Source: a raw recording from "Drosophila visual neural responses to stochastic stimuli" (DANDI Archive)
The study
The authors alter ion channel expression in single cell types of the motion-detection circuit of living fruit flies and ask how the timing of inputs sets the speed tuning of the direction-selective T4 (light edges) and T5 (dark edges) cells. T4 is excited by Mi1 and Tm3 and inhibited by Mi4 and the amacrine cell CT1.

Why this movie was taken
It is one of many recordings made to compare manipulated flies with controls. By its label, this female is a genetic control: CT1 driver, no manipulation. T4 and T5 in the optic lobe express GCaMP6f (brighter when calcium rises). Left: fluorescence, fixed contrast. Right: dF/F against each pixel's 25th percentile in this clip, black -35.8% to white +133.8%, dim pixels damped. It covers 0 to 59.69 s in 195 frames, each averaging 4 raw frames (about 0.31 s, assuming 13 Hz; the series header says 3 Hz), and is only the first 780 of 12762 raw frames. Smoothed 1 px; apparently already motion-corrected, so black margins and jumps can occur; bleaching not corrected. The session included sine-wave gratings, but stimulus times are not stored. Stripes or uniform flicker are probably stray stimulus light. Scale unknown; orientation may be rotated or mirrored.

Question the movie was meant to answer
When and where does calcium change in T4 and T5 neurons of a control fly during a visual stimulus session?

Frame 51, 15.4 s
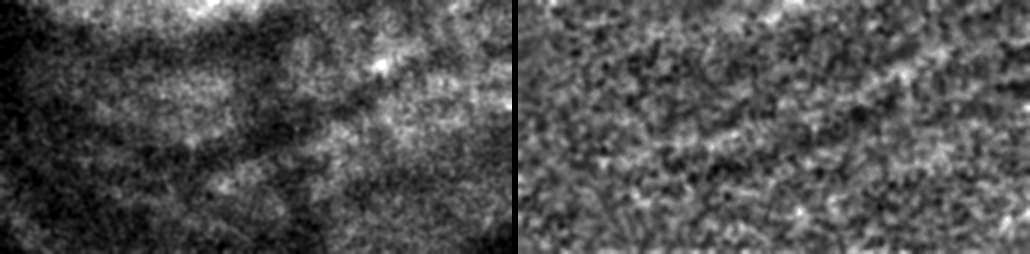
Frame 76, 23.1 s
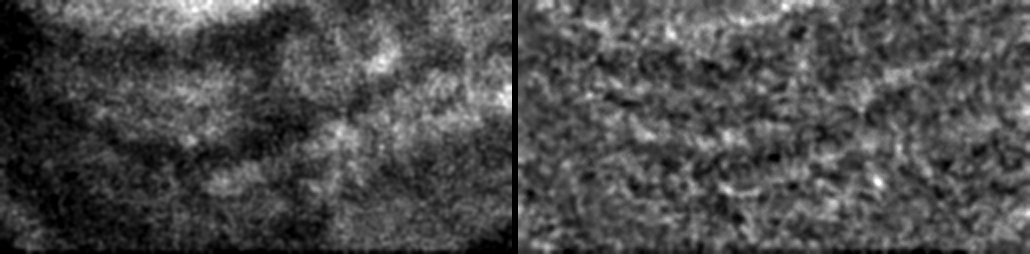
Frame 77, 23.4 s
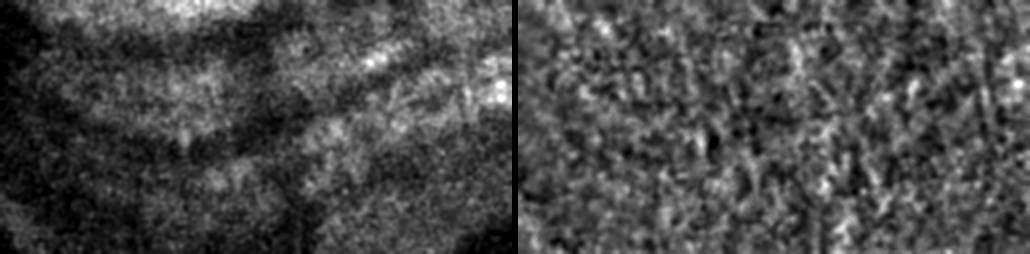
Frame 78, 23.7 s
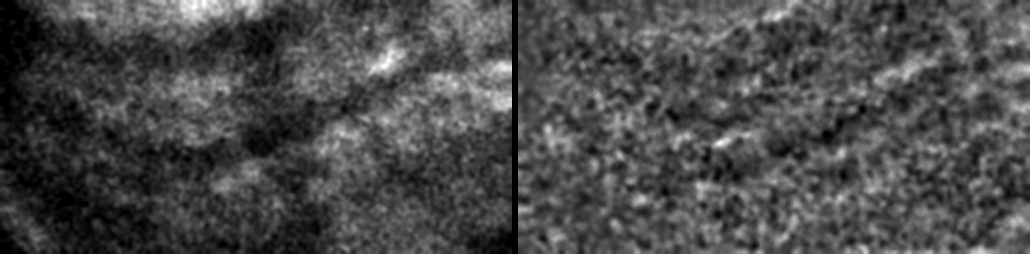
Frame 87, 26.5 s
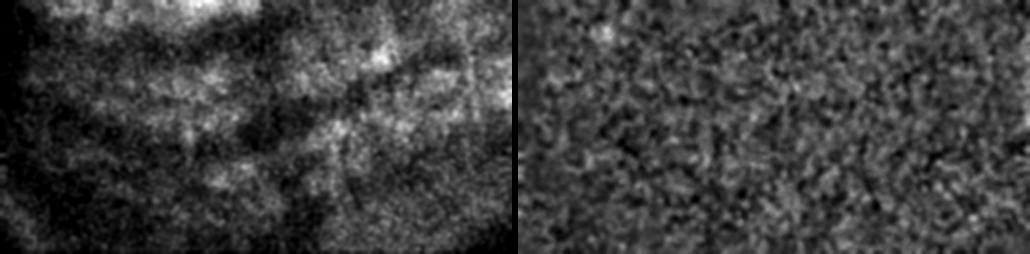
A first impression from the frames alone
Four outer-end calcium candidates fall about 12 s apart, suggesting a hidden stimulus rhythm. The notes list these events separately: faint patches at 11.7-12.0 s and 24.0-24.3 s, a crescent at 35.4-35.7 s and a strong focus at 47.4-48.3 s. The contact sheets show a weak diffuse lift at 11.7 s, the crescent at 35.7 s and the focus at 47.7 s. The 24.0-24.3 s event is known only from the notes. The spacing is about 12, 11.5 and 12 s, or half the interval between the two background swells. The summary says other flies burst near 0, 12, 24, 34 and 47 s. So this fly may not have been silent near 12 and 24 s; its outer-end cells may have answered weakly. From known anatomy, T4 and T5 axons share lobula plate layers, so one region could respond to both brightening and darkening. The shared rhythm and the T4/T5 mixture are inferences. The first two events are weak, the four sites may differ, and about 12 s was noticed after the fact.

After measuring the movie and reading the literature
Quiet fly weakly followed the hidden moving edges
Four faint flashes at one end of this fly's motion-detector terminals occur about when, in five other flies, a wave of activity reaches that same end, so they are best read as weak answers to unrecorded bright and dark edges sweeping back and forth across the screen.

T4 and T5 cells report moving light and dark edges, and their terminals form a map of visual space in the lobula plate, with one layer per direction. A moving edge should light up the terminals as a travelling wave, and the reverse movement should send a wave the other way in another layer.

In 5 of 5 sibling flies four waves run along the tissue in the first minute: left to right near 11-14 s and 23-26 s, then right to left near 33-36 s and 45-48 s, with the expected direction in 20 of 20 fits. In 4 of 5 the first pair uses a lower band and the second a higher one; the fifth does not show it. In 6 of 6 flies stray light is higher after waves 1 and 3 and lower after 2 and 4. That these are light and dark edges in two directions is inferred; the stimulus log is missing.

The main movie looked almost silent. After registration all four listed events are present at its outer end, at 11.7-12.0, 24.0, 35.4-35.7 and 47.4-47.7 s, from 68% to 181% dF/F. They are focal and survive without registration. At this end the sibling waves are seen at 11.4-12.6, 23.7-24.0, 34.5-35.7 and 46.8-48.3 s, directly in 16 of 20 cases. The events fall low, low, high, high, the siblings' order.

The statistics are moderate. The leftmost strip gives p = 0.005, but corrected for nine strips it is 0.076, and the two weak events alone give 0.06. Events at 29 and 43 s, off the schedule, are as large. The rest of the plane does not follow the waves convincingly. So the strong pair is well explained, the weak pair probably.

The first reader was right that a hidden stimulus probably paces the events. Two corrections: there are two sites and no 12 s autocorrelation peak, so it is not one region's rhythm; and a shared light-and-dark site is supported in four siblings but not shown in this fly.

Averaging four frames cannot create such focal events; the 60 s excerpt allows only one pass of each wave. Why only one end responds is untested.

The biology is established. Another group's T4/T5 recordings also begin with ON and OFF edges. The source paper could not be opened. What remains is practical: the sweeps recover missing stimulus timing in these files.

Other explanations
1. Chance alignment of spontaneous or noise events, at least for the 12 and 24 s ones. For: off-schedule events at 29 and 43 s; corrected p 0.076; weak pair p 0.06; rhythm noticed after the fact. Against: predicted times come from other flies; all-bin p 0.005 (0.038 unregistered); band order p 0.027. About 15%.
2. Displacement or z-motion artefact. For: banded motion frames elsewhere; jump trace rank 17 of 187. Against: small shifts at event frames, focal shape, no negative clusters, same times with and without registration. About 3%.
3. Stray stimulus light alone. For: background swells share the schedule. Against: light is broad and signed, events are focal, about 1 s long and occur on both rise and fall. Under 1%.
4. Whole-field brightening and darkening instead of movement. Against: activity travels and reverses in 20 of 20 sibling sweeps. About 1%.
5. An internal 12 s rhythm of one region. Against: two sites, no 12 s autocorrelation peak, same clock times across flies. Under 1%.

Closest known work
Nearest: PMC13211874 (opened): T4/T5 recordings 'always started by showing ON and OFF edges moving into four directions' for automatic region selection. Same: opening-probe practice, GCaMP6f in T4/T5. Differs: other laboratory, 20 degrees/s, other screen and order.
PMC8769539 (opened): T4/T5 terminals imaged with moving ON and OFF edges; retinotopic direction maps within lobula plate layers; systematic, with known stimuli.
PMC7069908 (opened, a check, review): T4 answers moving ON edges, T5 moving OFF edges, sharing four direction-specific layers.
PMC5047565 (opened): direction-specific layers of T4/T5 terminals, with gratings.
What is left as new: no biology; only the recovered timing of an unlogged stimulus in these files.

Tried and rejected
- 12 s autocorrelation of the outer region: best lag 23.7 s, no 12 s peak.
- Mean-trace correlation with siblings: weak, r 0.18, rank 10/187.
- Nine-bin corrected timing test: p 0.076, so not significant alone.
- Sweep across the rest of the main movie: not found beyond x about 110; x 210-260 (p 0.03) rests on one burst at 33.8 s and loses significance by rank (0.217).
- The 0.3, 29, 32 and 53-56 s bursts of the main movie do not lie on the fitted lines.
- A shared light/dark site in this fly: the circle at (35,140) rises at 11.7 and 24 s, but event maps correlate 0.33 (12/24 s) and 0.31 (35/47 s), no better than some opposite-direction pairs (0.24-0.31).
- Positive control: the kymograph finds strong sweeps in the siblings.
- Averaging and excerpting: four-frame averaging (0.31 s) and 1 px smoothing can blur but not create events lasting 2-4 frames in one place; projection is not involved; the 60 s excerpt limits the test to one pass and could flatter a chance rhythm.

